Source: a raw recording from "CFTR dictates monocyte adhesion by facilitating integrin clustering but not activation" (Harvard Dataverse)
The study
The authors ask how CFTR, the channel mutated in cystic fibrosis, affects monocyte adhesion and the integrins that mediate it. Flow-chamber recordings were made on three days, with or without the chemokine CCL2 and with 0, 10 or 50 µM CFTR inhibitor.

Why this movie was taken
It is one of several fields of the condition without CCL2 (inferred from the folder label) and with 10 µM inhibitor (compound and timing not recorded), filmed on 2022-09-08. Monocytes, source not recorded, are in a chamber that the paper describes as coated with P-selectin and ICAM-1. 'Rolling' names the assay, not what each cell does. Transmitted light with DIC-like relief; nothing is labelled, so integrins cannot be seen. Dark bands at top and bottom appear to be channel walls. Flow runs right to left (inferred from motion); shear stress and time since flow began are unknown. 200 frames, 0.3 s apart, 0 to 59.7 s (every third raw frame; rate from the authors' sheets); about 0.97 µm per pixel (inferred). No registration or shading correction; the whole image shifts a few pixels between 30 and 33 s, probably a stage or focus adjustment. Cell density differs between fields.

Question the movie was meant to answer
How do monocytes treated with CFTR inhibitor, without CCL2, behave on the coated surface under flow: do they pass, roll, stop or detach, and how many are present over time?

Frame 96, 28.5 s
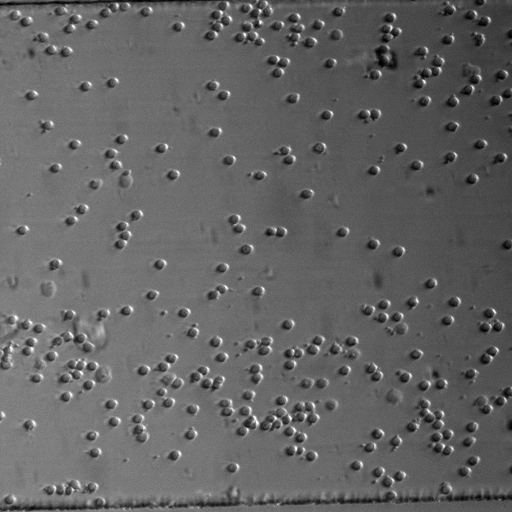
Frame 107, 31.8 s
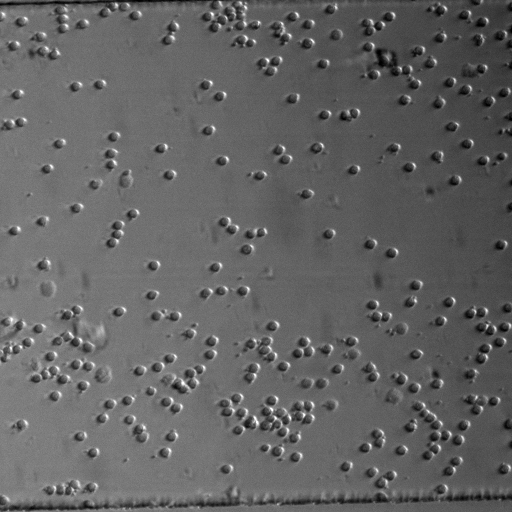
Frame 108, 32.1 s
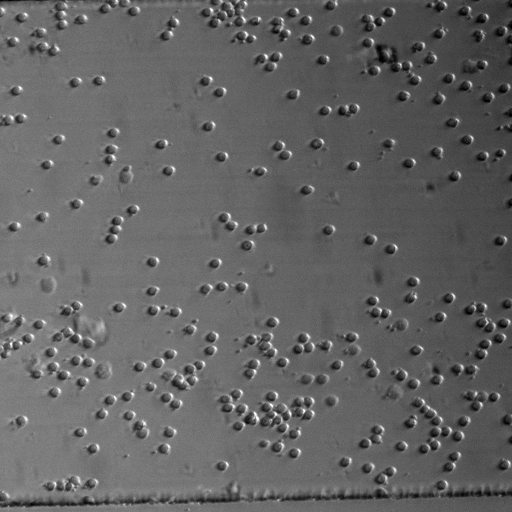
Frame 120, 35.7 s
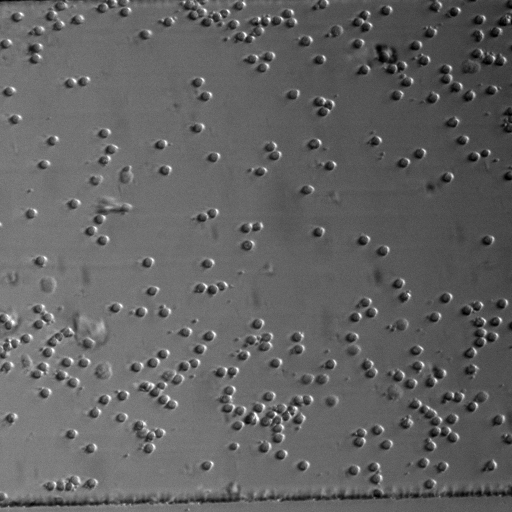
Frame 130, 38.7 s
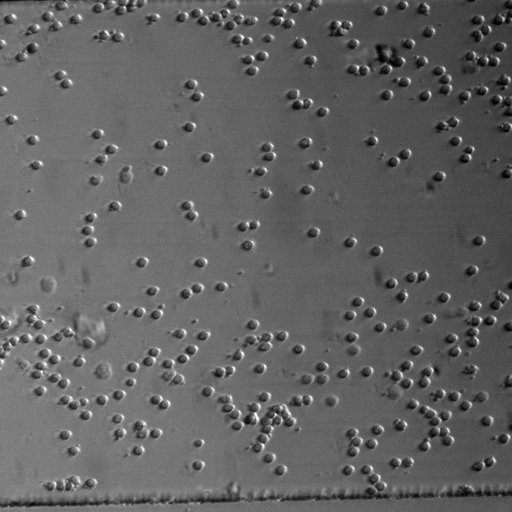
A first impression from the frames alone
A held cell rounds up, then within seconds becomes a broad, low-relief body without leaving its place. The frames show this cell holding its position, rounding by about 28 s, showing a pale fringe from about 47 s and widening into a low-relief body by the end. The fringe starts on the upstream side, where drag alone would not be expected to push membrane. A roller touches the cell at 51.9 to 53.4 s and does not dislodge it. Rounding followed by rapid swelling suits loss of the membrane barrier or of volume control, but fast lamellar spreading would look similar here. A chloride-channel inhibitor makes volume regulation worth considering, but this is one cell and the link is a guess.

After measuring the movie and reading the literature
A held monocyte flattens in place, probably spreading
One monocyte stuck to the chamber floor rounds up, grows a thin skirt and flattens in place over about 20 to 30 seconds without an obvious loss of content, and cells in a movie without the drug also flatten, so ordinary spreading is the likeliest reading, though no stain was used to prove it.

One cell of 47 held sites in this movie does what the reader described, more slowly. It begins oval with tails, is round by about 28 s, grows a pale skirt and ends as a wide, low-relief disc. What it means is not directly tested: there is no viability dye, volume marker or footprint image, and no real lysed cell for comparison.

The change itself is secure. A 4.1-pixel jump at frame 108 was corrected. Relief falls from 37.5 to 21.8 while two held controls stay level. The footprint grows from 274 to about 395 pixels, or from 316 if counted from the oval start. The files are single planes, every third raw frame, and the change shows in single frames, so projection or averaging did not make it. The skirt is visible by about 39 s and flattening runs to about 58 s. An upstream start is not secure, because every cell is lit on that side and the skirt appears on both sides across the flow.

Large loss of cytosol is unlikely. The DIC first moment, a proxy for dry mass, was 24.5 when round and about 30 when flat. Imposing a 50% loss on the flat cell gives 15.1, so such a loss would be detected; but an unchanged control drifted from 18.4 to 21.6, so losses under 20 to 30% cannot be excluded. Swelling by water would conserve mass and escapes this test. A thin skirt round an unchanged core argues against it by inference.

At least 4 of 144 held sites flatten in a movie without inhibitor, 3 of 160 with CCL2 plus 10 µM, 1 of 50 in another 10 µM field, 0 clear of 69 in a second no-inhibitor field and 0 of 80 at 50 µM. So flattening does not need the drug. Some results cut the other way: clear skirts like the target's were seen only in two other cells, both with inhibitor; only two no-inhibitor cells were cleanly measurable, their thresholded footprints barely changed, and one lost 14% of its moment. Counts were by eye, unblinded, and too small to compare rates.

The nearest paper opened, PMC6471475, describes neutrophils flattening within 100 s at about 0.1 µm/s, close to my rough 0.15 µm/s. What is left as new is only one example in this assay. The record's abstract does not mention it and the paper was not available. Ordinary spreading is about 80% likely.

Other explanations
Lysis with large loss of cytosol (about 6%). For: final low relief. Against: the moment does not fall, while a 50% loss would be detected; the skirt surrounds an intact core for many seconds. Losses below 20-30% are not excluded. || Osmotic swelling or failed volume control (about 10%). For: a broader, smoother body; mass would be conserved, so the moment cannot exclude it. Against: a thin skirt round an unchanged core is not an inflating sphere (inference). || Inhibitor-specific effect (below 5%; may overlap with the two above). For: both clear skirt look-alikes elsewhere were in 10 µM movies. Against: at least 4 of 144 held sites flatten without inhibitor and 0 of 80 at 50 µM. Counts are too small for a rate test. || Focus change or a second cell on top (about 2%). Against: steady neighbours; contacts are transient and the change continues between them. || DIC direction may explain the upstream impression, not the growth.

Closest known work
PMC6471475 (opened, passages), the nearest: review of neutrophil spreading, spherical to flattened within 100 s, about 0.1 µm/s. Same: flattening of an adherent round phagocyte on this time scale. Differs: neutrophils, not monocytes with a CFTR inhibitor under flow. || PMC5575107 (opened, passages): neutrophils spread on glass in under 100 s, with wrinkled surface as membrane reservoir. Differs: cell type, static glass, FRAP readout. || PMC13685610 (opened, passages): work citing the CFTR study as its own; names spreading as the step after firm adhesion; no single-cell spreading under CFTR inhibitor in the passages read. Left as new: only a single example in this particular assay.

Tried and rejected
Threshold segmentation in a large box merged passing neighbours. The first detector ranked the target weakly (0.79); a relief-amplitude detector recovered it (0.62) but also flagged departures, wall shadows and dirt, so sites were judged by eye, not blind to condition. Moment and footprint failed in crowded cells: no-inhibitor 350,256, 310,251 and 404,316, CCL2 160,371 and both no-inhibitor field 2 candidates have no usable before-and-after measure; 10 µM 105,329 has a neighbour that spoils its footprint (142 px late against 138 early). No-inhibitor 440,154 loses relief (81 to 42) with little widening (6.23 to 6.50 px). Pre-existing flat bodies mostly gave too much scatter. Median relief ratio of held sites was 0.93-0.98 in all six movies, so there was no large field-wide focus loss. Projection or averaging: the files are single-plane, every third raw frame, so there is no projection; subsampling hides fast steps but cannot create a 20-30 s change. My medians were used for measurement only; the change is visible in single frames.

